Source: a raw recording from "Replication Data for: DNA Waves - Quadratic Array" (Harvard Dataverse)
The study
The authors drive solutions of purified, fluorescently stained DNA by pressure through a square array of fixed micropillars and film them by widefield fluorescence. DNA length, concentration, buffer and pressure vary between recordings. This is cell-free polymer physics: no cells or enzymes, and single molecules are not resolved.

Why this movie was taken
It is one of many conditions, not chosen for what it shows. Phage T4 DNA (about 166 kbp) at 422 ng/µL in 5x TE with beta-mercaptoethanol (inferred 3%). The file name gives driving pressure changing from 0 to 1500 mbar; times of the changes are unknown. Grey is DNA-bound dye (YOYO-1 per the paper); brightness roughly follows local DNA amount and illumination. Pillars (about 18 µm pitch) and walls are dark. Single panel, 10x, mid-array (inferred), about 2.13 µm/pixel (inferred). 475 frames, 84.2 ms apart, 0.00 to 39.91 s, exposure 19 ms. Whole recording: raw frames averaged in equal time bins, which blurs fast motion, and resized from 512 to 384 px; one fixed contrast, gamma 0.8. Flow direction along the channel is not recorded, and fluid can pass several pillars between frames.

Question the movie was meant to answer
How is the DNA fluorescence distributed among the pillars, and does it change over time as the driving pressure is changed?

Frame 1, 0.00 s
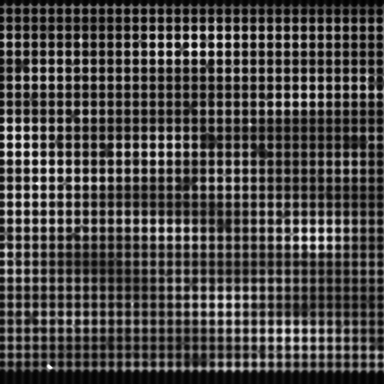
The system is a crowded solution of T4 DNA threaded through a fixed lattice of pillars. Each molecule, about 166 kbp, has a contour length near 56 µm, roughly three pillar pitches, but at rest it coils to a few micrometres. The solution should be well above its overlap concentration: the shorter lambda DNA is already about fourfold above overlap at 400 µg/mL in 5x TE (PMC10893274). Neighbouring coils therefore interpenetrate and entangle, so the liquid can store elastic stress as well as flow. When pressure forces it through the gaps, chains should be squeezed, stretched and then partly released at each row. If stretching outpaces relaxation, elastic stress can destabilise the flow even at negligible inertia. In related square pillar arrays, DNA solutions form device-scale concentration waves at high flow velocity (PMC10893274). Raising the pressure to 1500 mbar probes whether that happens here.

At this moment DNA occupies nearly all the pore space between the side walls, but unevenly: broad, soft-edged bright patches many pillars across alternate with dimmer regions, with no regular spacing or sharp fronts. Their elongation along the channel suggests shear or earlier flow drew them out, though incomplete mixing could also produce them. A few small dark spots cover gaps, probably trapped debris excluding DNA, and compact bright specks may be aggregates. One frame cannot show whether the solution is moving.

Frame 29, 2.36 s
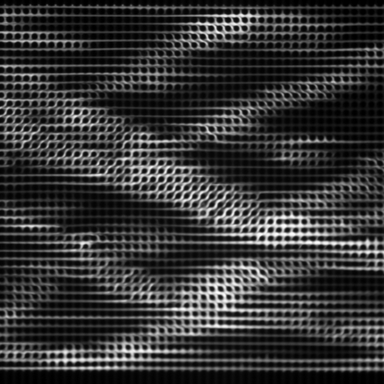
The DNA solution has switched from rest to strongly driven, probably because the pressure came on. Until 1.94 s its patches and specks held position, so the liquid was virtually stationary. Motion starts at about 2.0 to 2.1 s, and the DNA then reorganises in two steps. By 2.19 s it has left most cross-gaps and runs as parallel threads along the open lanes across nearly the whole channel, with only faint oblique bands. By 2.36 s it has sorted into strong oblique bands many pillars wide, separated by depleted regions where it survives mainly as those threads. Diffusion of entangled T4 coils is far too slow for this, so flow must have carried them. Emptying of the gaps behind pillars thus comes first and the coordinated bands grow out of it.

Inside the bands, DNA links neighbouring lanes through slanted strands that lean opposite to their band: bands of opposite slope carry mirror-image strands. This suggests entangled chains stretched around pillars and pulled sideways by elastic stress, consistent with an elastic instability that gathers DNA into waves. Tension is inferred, since single molecules are unresolved. The dark spots and specks are no longer recognisable, probably swept away.

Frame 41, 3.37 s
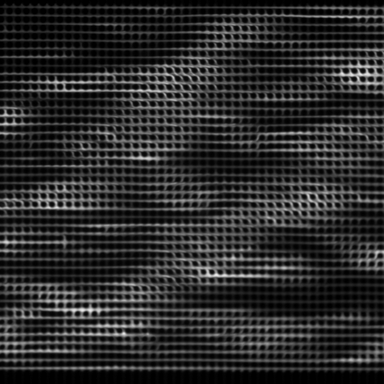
The DNA waves are not settling into a fixed pattern: the broad bands break up and are replaced by fainter, smaller ones while DNA is still driven through the array. The long band that crossed mid-channel at 2.36 s loses coherence by about 2.86 s, and DNA spreads into the formerly depleted lanes. Some oblique bands of the opposite slope last longer or re-form. Patches also drift along the channel toward one end at roughly 0.25 to 0.3 mm/s, so transport as well as reshaping changes each place within a few tenths of a second.

This fits an unsteady elastic flow in which DNA-rich regions are carried along, sheared apart and regathered. Meanwhile the channel's fluorescence falls to about half its resting level by 3.37 s. Start-up flow has probably swept DNA from the cross-gaps into fast lanes and out of view quicker than it is resupplied, though altered dye emission in stretched chains could contribute. The weaker contrast may also mean that a start-up burst of chain stretching has partly relaxed. Strands still lean opposite to their band, now mostly in the bands of one slope, so the link between pillar-scale deformation and band orientation survives the break-up.

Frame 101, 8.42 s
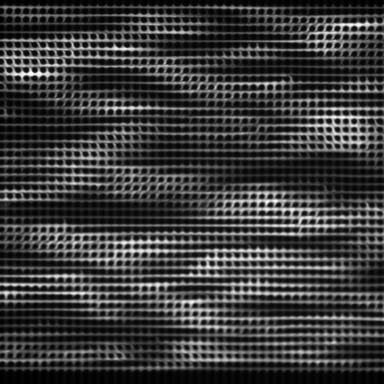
The driven DNA solution has settled into a sustained, fluctuating state: bands keep forming and disappearing, with no return to uniform mixing and no fixed pattern. The whole pattern drifts downstream at about 0.34 mm/s while it reshapes. Even when followed along that drift, it has lost most of its likeness after 0.42 s and nearly all after 0.84 s, so bands are both carried along and remade. Fluorescence has recovered to about 0.7 of its resting level. The dim moment at 3.37 s was therefore a start-up transient rather than a chance fluctuation; a companion recording at 0 to 2000 mbar shows a similar dip about a second after its flow starts.

In the same lower part of the channel, a band of one slope at 4.21 s gives way to the opposite slope by 7.58 s, and the strands reverse their lean too. A pillar defect is therefore unlikely to set the tilt. In related square arrays the local orientation of stretched DNA also switches between left and right (PMC10893274).

A much denser bundle enters at the upstream end by 4.88 s, is drawn into a thread over 20 pitches long by 5.30 s, hooks around pillars near the downstream end and has almost left by 5.72 s. Its front covers about 22 pitches in 0.17 s, roughly 2.4 mm/s, so the open lanes can carry DNA several times faster than the pattern drifts.

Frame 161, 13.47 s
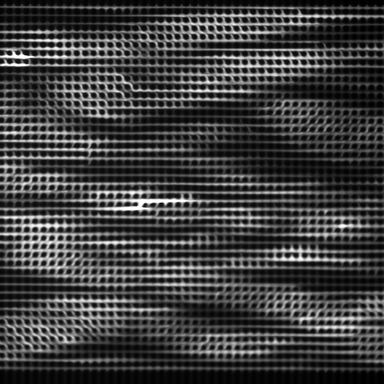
The DNA waves persist, and dense strands now arrive repeatedly and snag on pillars. A compact bright clump appears at 10.10 s, a loop around a pillar at 10.95 s, and at 11.79 s a strand stepping obliquely across about five pillar columns and four rows. At over 100 µm, that strand exceeds one T4 contour length, even allowing for stretching by the dye, so it is probably a bundle or aggregate of many entangled molecules; a stained fibre is possible. It holds its pillars until 12.46 s, then contracts to a hairpin in nearly the same place by 12.63 s. It next gathers into a dense clump one row over, slips off, and by 13.47 s lies drawn out in two linked lanes several pitches farther downstream. Drag has probably pulled it round its pillars piece by piece.

Another bundle enters at the upstream end by 11.96 s and crosses nearly the whole view by 12.46 s, over 1 mm/s. It then hooks near the downstream edge and stays put for 0.84 s, outlasting the bands, as expected if it is caught.

The hairpin and this hook close on the upstream side with their arms pointing downstream, the way the bands drift, as drag would arrange them. Meanwhile a long band at 9.26 s gives way to the opposite tilt and then recurs, so the strands are not needed to sustain the waves.

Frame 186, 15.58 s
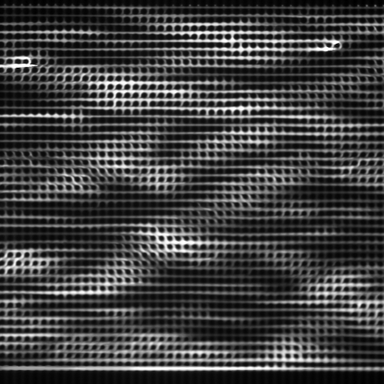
The DNA waves stay in the same restless state, while dense strands now hold on pillars long enough to act as flow markers. The hook near the downstream end keeps its place for the whole 2.1 s, and a second, visible by 14.15 s near the upstream end, sits in the same few pillars until now, when it is a clear U around one pillar. Both close on the upstream side, so flow runs from the second hook toward the first, in agreement with the pattern drift and the bundles that crossed the view. Like a rope over a peg, each probably holds because drag on its two arms nearly balances. The first hook's arms each extend over three pitches before leaving the view, too long in total for one T4 molecule, so bundles remain likely.

Around these fixed hooks, bands of both slopes replace each other within about 0.4 s, with strand lean still opposite to band slope. Snagging therefore does not pin the waves, and nothing yet signals a change in driving pressure.

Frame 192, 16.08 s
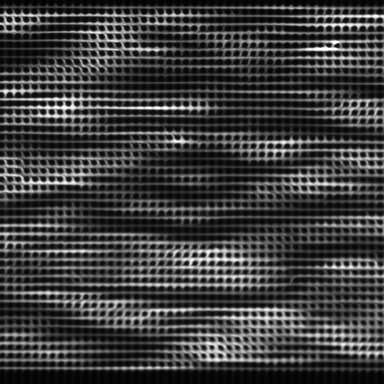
The DNA waves travel along the channel while they reshape, and one snagged bundle has slipped free. A dense patch in the lower half moves about six pillar pitches in 0.25 s, roughly 0.4 mm/s, from the second hook's end toward the first. A band near the lower wall drifts the same way more slowly, so transport accounts for part of the rapid turnover. These are pattern speeds; the solution itself may move faster through the gaps.

As the patch passes and dims, DNA fills the depleted region behind it: slanted strands link the lanes there, then become a broad new patch that brightens almost in place. Stretched chains are probably gathering DNA as well as being carried with it.

The first hook shortens toward its arms' end by 15.66 s and is gone by 15.75 s, as expected if drag pulled it downstream. The second stays on its pillar, but one arm has faded, probably because it is slipping around.

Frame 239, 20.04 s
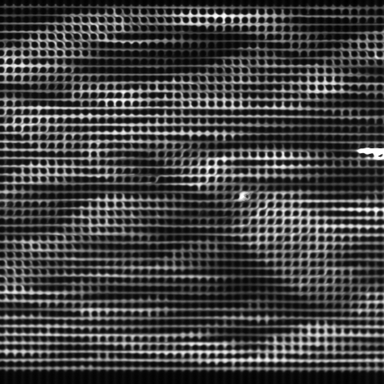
The DNA solution abruptly loses much of its drive at about 18.3 s, most likely because the pressure was lowered, though a blockage outside the view could look similar. Between 18.27 and 18.36 s the change from frame to frame drops by about a third, in every part of the channel at once. The pattern's downstream drift falls from about 0.32 to 0.18 mm/s and to roughly 0.15 mm/s by 19 to 20 s. Bands with leaning strands survive this step, so the tilted state outlives full drive, but they now stay recognisable for longer and cross-gaps begin to refill.

Before the drop, the waves sometimes organise on a larger scale. Two opposite bands meet in a broad V at 17.43 s, and a single long band dominates at 18.02 s; one of the other slope follows at 18.69 s, already in the weaker flow. Strand lean still mirrors band slope.

The second hook has let go: a dense body, probably that same bundle, travels about 37 pillar pitches downstream by 18.69 s, shifting two or three rows toward the nearer side wall, and is gone by 19.37 s. Its pace is uneven, probably from catching on pillars and slipping free; it is held near the downstream end from about 17.93 s, before the flow weakens. A denser mass enters at the upstream end by 19.37 s, and a small clump appears mid-channel by 19.62 s, wrapping single pillars as it hops slowly downstream.

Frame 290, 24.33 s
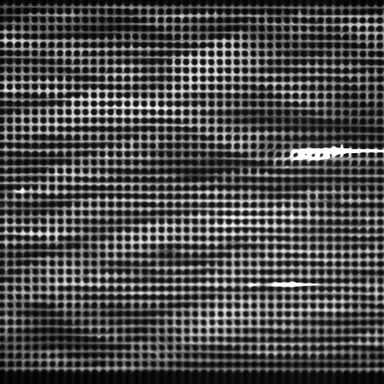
The DNA solution keeps slowing after the drop in drive, and the banded state fades gradually rather than at a step. The pattern's downstream drift falls from about 0.13 mm/s near 20 to 21 s to 0.06 mm/s near 23 s and about 0.05 mm/s near 24 s. Such a slow tail could come from residual pressure bleeding off, or from the flow draining through a viscous, elastic liquid. A companion recording at 0 to 2000 mbar shows the same sharp step and long tail, which favours a pressure change over a chance blockage. Opposed bands and leaning strands weaken by 21.47 s. From 22.23 s DNA refills the depleted cross-gaps, mostly as straight links, and fluorescence returns to nearly its resting level. Stretching now probably competes less well with chain relaxation, so lateral elastic pulling fades.

A speck keeps to one lane at about 13 pitches per second (0.24 mm/s), while the broad pattern drifts downstream at only about 3. That gap suggests DNA held behind pillars exchanges with faster lanes and slows the patch, or that the patch is a wave moving relative to the fluid.

The small clump hops from pillar to pillar, gaining a few rows sideways, and is drawn into a lane thread by 20.97 s. The dense mass advances until about 21.5 s, then its front holds at one pillar column, with a taut tail trailing upstream, probably entangled. A spindle-shaped bundle passes freely nearby, so snagging, not stopped flow, holds the mass.

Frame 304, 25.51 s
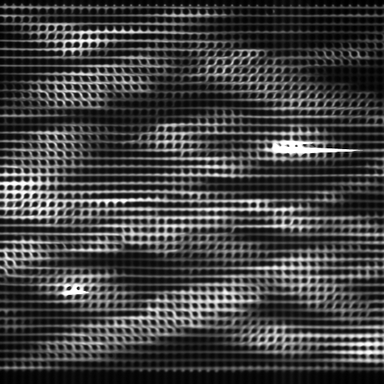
The DNA solution has abruptly re-entered its unsteady wave state, probably because driving pressure rose again, though a cleared blockage could do the same. Until 25.09 s flow was weak and still slowing: the free spindle bundle drifted downstream at about 10, then 7 pitches per second, while DNA filled the cross-gaps. By 25.34 s a body that is probably the same spindle is some 17 pitches farther on, a jump of at least 1.2 mm/s.

In that same quarter second, DNA empties from the cross-gaps and gathers into opposed bands, with strands again leaning opposite to band slope. Contrast deepens by 25.51 s. This repeats the start-up response, so the transition seems reversible and set by flow strength. Some bands echo the slope and place of earlier faint patches, which may have seeded them.

Stronger drag also moves the snagged mass forward about two pitches, drawing its tail into view, while the spindle compacts around a few pillars, probably caught.

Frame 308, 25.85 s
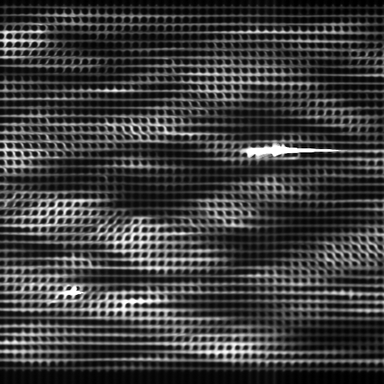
The DNA solution has resumed the sustained wave state after the restart, with bands already replacing one another. The long band in the lower half loses coherence within about 0.2 s. Its leaning links become nearly straight, and opposite-leaning links then appear in much the same region as part of a band of the other slope. Sideways tension on the entangled chains may relax before building the other way, although oppositely tilted DNA arriving from upstream could look similar. Mid-channel, two opposed bands now meet in a shallow V, each arm carrying strands that lean against its slope.

Transport contributes: a bright patch near the upper wall drifts about seven pitches downstream in 0.34 s, close to the 0.4 mm/s seen earlier, while others move more slowly.

The dense mass creeps forward, its front by about three pitches and its tail by about two. It is lengthening and narrowing, as expected of an entangled bundle dragged past pillars. The compacted spindle stays put, strengthening the view that it is caught.

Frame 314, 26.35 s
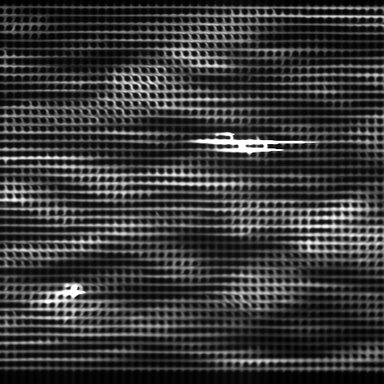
The DNA solution stays in its driven wave state, and one tilt change can now be attributed to transport. As the downstream arm of the mid-channel V fades, links of the opposite lean enter its place from upstream and keep drifting downstream. This supports last note's alternative, at least here, over local relaxation and rebuilding of tension. Elsewhere the upper half becomes one long oblique band, its strands still leaning against the slope.

The spindle bundle holds its pillars while a DNA-rich patch drifts about seven pitches downstream past it (roughly 0.27 mm/s) and ends up surrounding it. The solution therefore flows around a snag without the wave stopping there.

The dense mass advances its front six or seven pitches, while its tail draws in and the body splits into strands in two or three adjacent lanes, looping around pillars. Pillars are probably combing the entangled bundle apart. One strand's upstream end later lengthens by about two pitches, perhaps as arriving DNA collects on it rather than moving against the flow.

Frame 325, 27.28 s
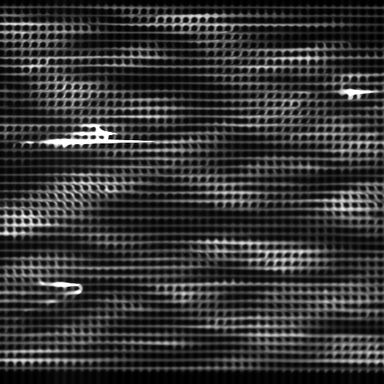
The waves continue at full drive, while the snagged bundles behave like ropes paid out around pegs. The dense mass reveals that its strands stayed connected: its side-lane part holds near the same pillars and shrinks until 26.69 s, while the main-lane front runs ahead. By 26.78 s almost everything lies in one lane as a thread over 20 pitches long, so my combing-apart reading was too strong. Its front then nearly stalls, and its upstream end rushes about 12 pitches forward in 0.17 s (roughly 1.3 mm/s). This piles the DNA into a compact body across several lanes, probably a new snag with built-up tension recoiling or drag pushing the rear in. Thin ends then extend again.

The caught spindle thins into a clear U whose bend stays on one pillar, its arms pointing downstream, probably because loose DNA is stripped or pulled straight. Another bundle enters upstream by 26.94 s.

Around them, the long upper band gives way to opposed bands, with strands still mirroring band slope, so no pressure change is evident.

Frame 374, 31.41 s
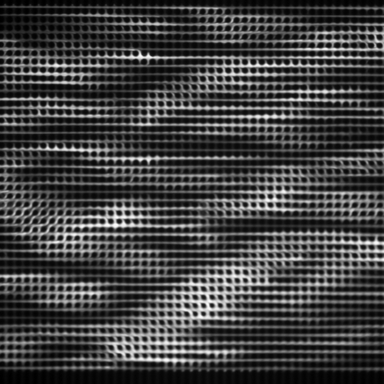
The solution sheds its visible dense bundles while the DNA waves continue, so the waves do not depend on those large snags. By 27.95 s the dense mass spans two linked lanes at the downstream edge, its ends still trailing upstream. The U-shaped bundle holds the same pillar then, but both are gone by 28.63 s, presumably released by drag. The newcomer catches little by comparison: it keeps nearly to its rows and averages about 20 pitches per second (0.35 mm/s) until it reaches the downstream edge at 29.30 s. That resembles earlier patch speeds, though brief stops could be missed.

Bands of both slopes still replace one another within about 0.7 s. By 31.41 s one oblique band extends from near the lower wall across more than 30 pillar columns, with an oppositely tilted band downstream. Strands in each lean against its slope, so sideways deflection of entangled chains remains coordinated over hundreds of micrometres. Strong contrast and sparse cross-gaps between bands give no sign of another slowdown.

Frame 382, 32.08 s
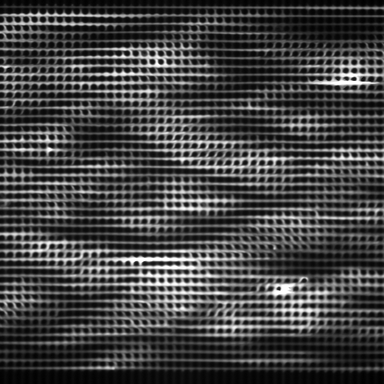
The DNA solution keeps its driven waves while two new dense bundles arrive, and one shows that cargo can outrun the bands. Neither bundle is recognisable at 31.83 s. By 32.00 s the lower one lies about 11 pillar columns inside the upstream edge, so if it entered there it travelled at least about 1.1 mm/s. By 32.08 s it has moved less than one more pitch and wraps a pillar, with a small hook on its upstream side, so it has probably snagged.

The long lower band first steepens its leaning links, and by 31.66 s encloses a depleted hollow. That hollow moves about two pitches downstream in 0.08 s (roughly 0.5 mm/s), then fills as links straighten into a broad patch by 31.83 s. Stretched chains may be relaxing and spreading there, though DNA could also be carried in. Links of the opposite lean follow on its upstream side. In the upper half, an oppositely sloped band stays recognisable from 31.66 s while drifting downstream, outlasting many earlier bands. Refilled cross-gaps soften the contrast now, but this could be another fluctuation.

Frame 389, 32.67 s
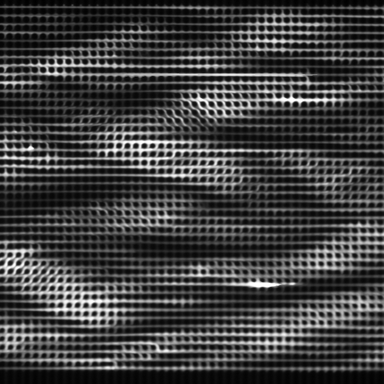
The DNA solution stays at strong drive, and its two new bundles show different stages of being pulled out around pillars. The lower one loops its pillar until 32.33 s, then straightens into a spindle in one lane by 32.67 s, its front only about three pitches farther downstream, so friction or entanglement probably still brakes it. The upper one winds around several pillars until 32.33 s, then becomes a hook. Between 32.58 and 32.67 s its downstream arm lengthens by at least 15 pitches while the bend keeps its column. If that is the same bundle paying out, its tip moves at roughly 3 mm/s or more, hinting that lanes flow much faster than the patterns drift.

Meanwhile the upper oblique band joins an opposite one in a broad V by 32.33 s. Lower down, a band with opposing strand lean gathers DNA and grows upstream, so advection alone does not explain it. Deepened depletion between bands confirms that the earlier softening was a fluctuation.

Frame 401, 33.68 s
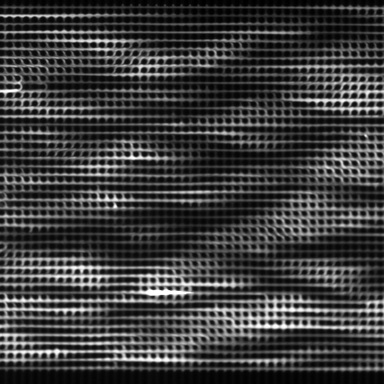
The DNA waves stay fully driven, while the upper bundle reveals fast lane flow and then a new catch. Its long hook is gone by 32.84 s, when a dense body appears near the downstream edge, one row over. If this is the same bundle, its upstream end slipped off and jumped about 30 pillar pitches in 0.17 s, roughly 3 mm/s. This strengthens the hint that lanes outrun the patterns by several-fold. The body holds its pillars until about 33.34 s, then yields about three pitches, becoming a small U with arms downstream.

The lower bundle advances about ten pitches by 33.17 s, shifts one row toward the nearer wall and folds around pillars. Its upstream end then stays fixed while its front draws out into a spindle again, probably drag pulling DNA from a snag.

In the downstream lower band, leaning links straighten by 32.84 s as opposite-leaning links appear on its upstream side. By 33.68 s a long band of the other slope dominates farther upstream, its strands again leaning against it.

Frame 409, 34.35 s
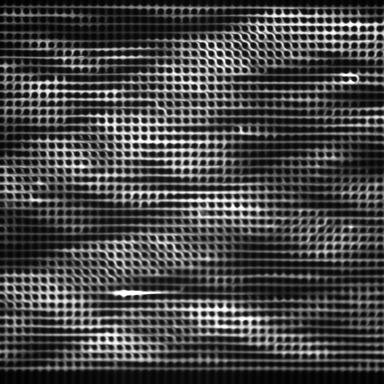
The DNA solution stays fully driven until 33.93 s and then abruptly loses drive, most likely because the pressure fell again, though a blockage outside the view could look similar. By 34.10 s the change from frame to frame has dropped by about a third across the whole channel, and the pattern's downstream drift falls from about 0.32 to 0.20 mm/s. This repeats the step at 18.3 s. Until then bands of the same tilt line up: by 34.02 s several long bands with one slope are stacked across the channel, their strands all leaning against it, so sideways deflection of entangled chains can be coordinated over much of the channel width.

In the upper-middle band, links steepen sharply by 33.93 s, then largely give way by 34.35 s to a broad patch with straighter links, while fluorescence rises toward its resting level. With weaker drag, DNA probably relaxes and flows back into the cross-gaps. Strong lean persists elsewhere, so elastic tension or its imprint outlasts the drop.

The lower bundle shows how it is tethered: a faint hook around a pillar holds its upstream end while its front advances three to four pitches, thinning the tail, probably as drag pulls DNA off the snag. The small downstream U is gone by 33.93 s, presumably released. Near the upstream edge, a newly arrived bundle forms another U by 34.27 s, arms downstream.

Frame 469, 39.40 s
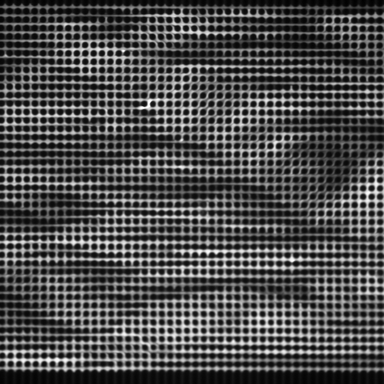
The DNA solution keeps slowing after its second loss of drive, and the banded state fades over several seconds. The pattern's downstream drift falls from about 0.16 mm/s near 35 s to 0.10 mm/s near 37.5 s and 0.05 mm/s near 39 s, while fluorescence climbs back to its resting level. Opposed bands with leaning strands are still evident at 35.19 s, over a second after the drop, so tilted chains outlast full drive here as they did after 18.3 s. Contrast and lean weaken between then and 36.88 s. From 37.72 s DNA increasingly refills the cross-gaps as straight links, and by 38.56 s patches remain recognisable for 0.84 s, drifting downstream only about two to three pitches. Chains now have more time to relax between pillars, though not fully: a pattern moving at 0.05 mm/s passes a pillar every 0.4 s, while even dilute lambda DNA, much shorter than T4, relaxes in 1.4 s (PMC10893274).

Sideways deflection has accordingly not vanished: one long oblique band keeps links leaning against its slope, beside a depleted hollow that also drifts downstream. A compact bundle, probably the same one, shifts two or three pitches downstream and about two rows sideways in that time. The earlier spindle is gone by 35.19 s, while the upstream U is pulled out into a thread. A stepping strand, visible from about 35.45 s, slips round its pillars and is drawn into one lane by about 36.8 s.

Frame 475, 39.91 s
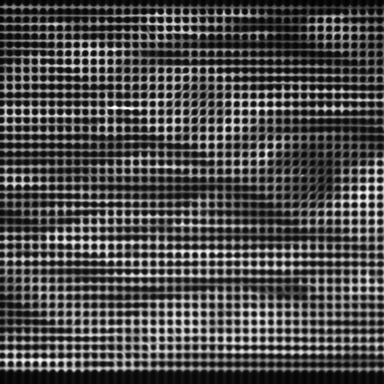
The DNA solution stays in its weakly driven state to the end of the recording, still flowing but no longer building and replacing bands. The same patches persist for the whole half second while cross-gaps fill further near the downstream edge. The depleted hollow drifts downstream about two to three pitches (roughly 0.1 mm/s), while the broad patch nearer the upper wall hardly moves. DNA therefore probably exchanges between lanes and slower regions behind pillars at locally different rates.

The compact bundle, which stepped across two lanes at 39.40 s, pulls almost straight into one lane by 39.57 s. Its downstream tip advances about four pitches and its upstream end somewhat less, so even this weaker drag seems to draw it off its pillar and lengthen it.

Links around the hollow still lean against their band. Either some elastic tension remains or the pattern is a slowly fading imprint of the driven state; the recording ends before separating these.

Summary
Entangled T4 DNA forms an elastic liquid that pillars deform as pressure drives it through the lattice. At rest (0.00 to 1.94 s), DNA fills nearly all the pore space in soft, static patches. Within 0.4 s of the start it leaves the cross-gaps for threads along the lanes (2.19 s), then gathers into oblique bands many pillars wide (2.36 s). Bands of both slopes then drift downstream at about 0.3 mm/s and lose their identity within 0.4 to 0.8 s. At 18.3 s the flow drops abruptly, to little more than half its drift speed, and then decays for seven seconds, to about 0.04 mm/s by 25 s; bands weaken and DNA refills the cross-gaps, mainly from 21 to 22 s onward. Full drive and bands return within a quarter second by 25.34 s. A second abrupt drop at 34.0 s is followed by the same slow decay. At 39.91 s the solution still flows weakly, with filled cross-gaps and lingering tilted links.

An elastic instability, in which stretched chains pull DNA sideways faster than they relax, best explains this, though tension was not measured. Dense bundles snagged, paid out around pillars and slipped free, confirming the flow direction, but the waves did not need them.

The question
The movie answers largely. It clearly shows how DNA is distributed: nearly filling the pores at rest (0.00 s), gathered into opposed oblique bands with depleted cross-gaps between them under strong drive (15.58, 25.85, 32.08 s), and largely refilling the cross-gaps when flow weakens (39.91 s). The flow changes abruptly, across the whole channel, at about 2.0, 18.3, 25.2 and 34.0 s. After the rises the distribution follows within tenths of a second; after the drops it takes several seconds. The channel also holds less fluorescence when driven, averaging about 0.7 of its resting level, with a dip to 0.5 at 3.4 s and another to 0.6 at 27.1 s, each one to two seconds after a start. Linking these steps to pressure remains inference, because switching times are unknown, but a companion recording at 0 to 2000 mbar shows the same steps, start-up dips and slow decay. The movie gives no threshold pressure, and brightness is not calibrated to concentration.

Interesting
1. Strands lean opposite to their band's slope, in mirror image for the two tilts. Sideways deflection of entangled chains may set wave orientation. The pattern is well supported, the cause only moderately; in related square arrays, polarised imaging shows stretched DNA switching between left and right orientation (PMC10893274). Sparse labelled tracer molecules, flow-velocity mapping, or a rotated or hexagonal lattice could test it.

2. Dense bundles over 100 µm long, exceeding one T4 contour length, hook pillars and pay out like ropes. Some apparently move at 2 to 3 mm/s, while bands drift at roughly 0.3 to 0.4 mm/s. DNA may exchange between fast lanes and slower regions, though bundle identity between frames is uncertain. Faster imaging with tracer beads would measure the lag; filtering or nuclease treatment would test whether the bundles are DNA aggregates.

3. The response is lopsided: bands appear within a quarter second of a rise in drive but outlast a drop by seconds, some return near earlier faint patches, and tilted links persist in weak flow. Because the flow itself decays slowly after each drop, slow chain relaxation and slow loss of drive cannot yet be separated; confidence in a true memory is low. Repeating logged pressure steps with varied rest times would test it.

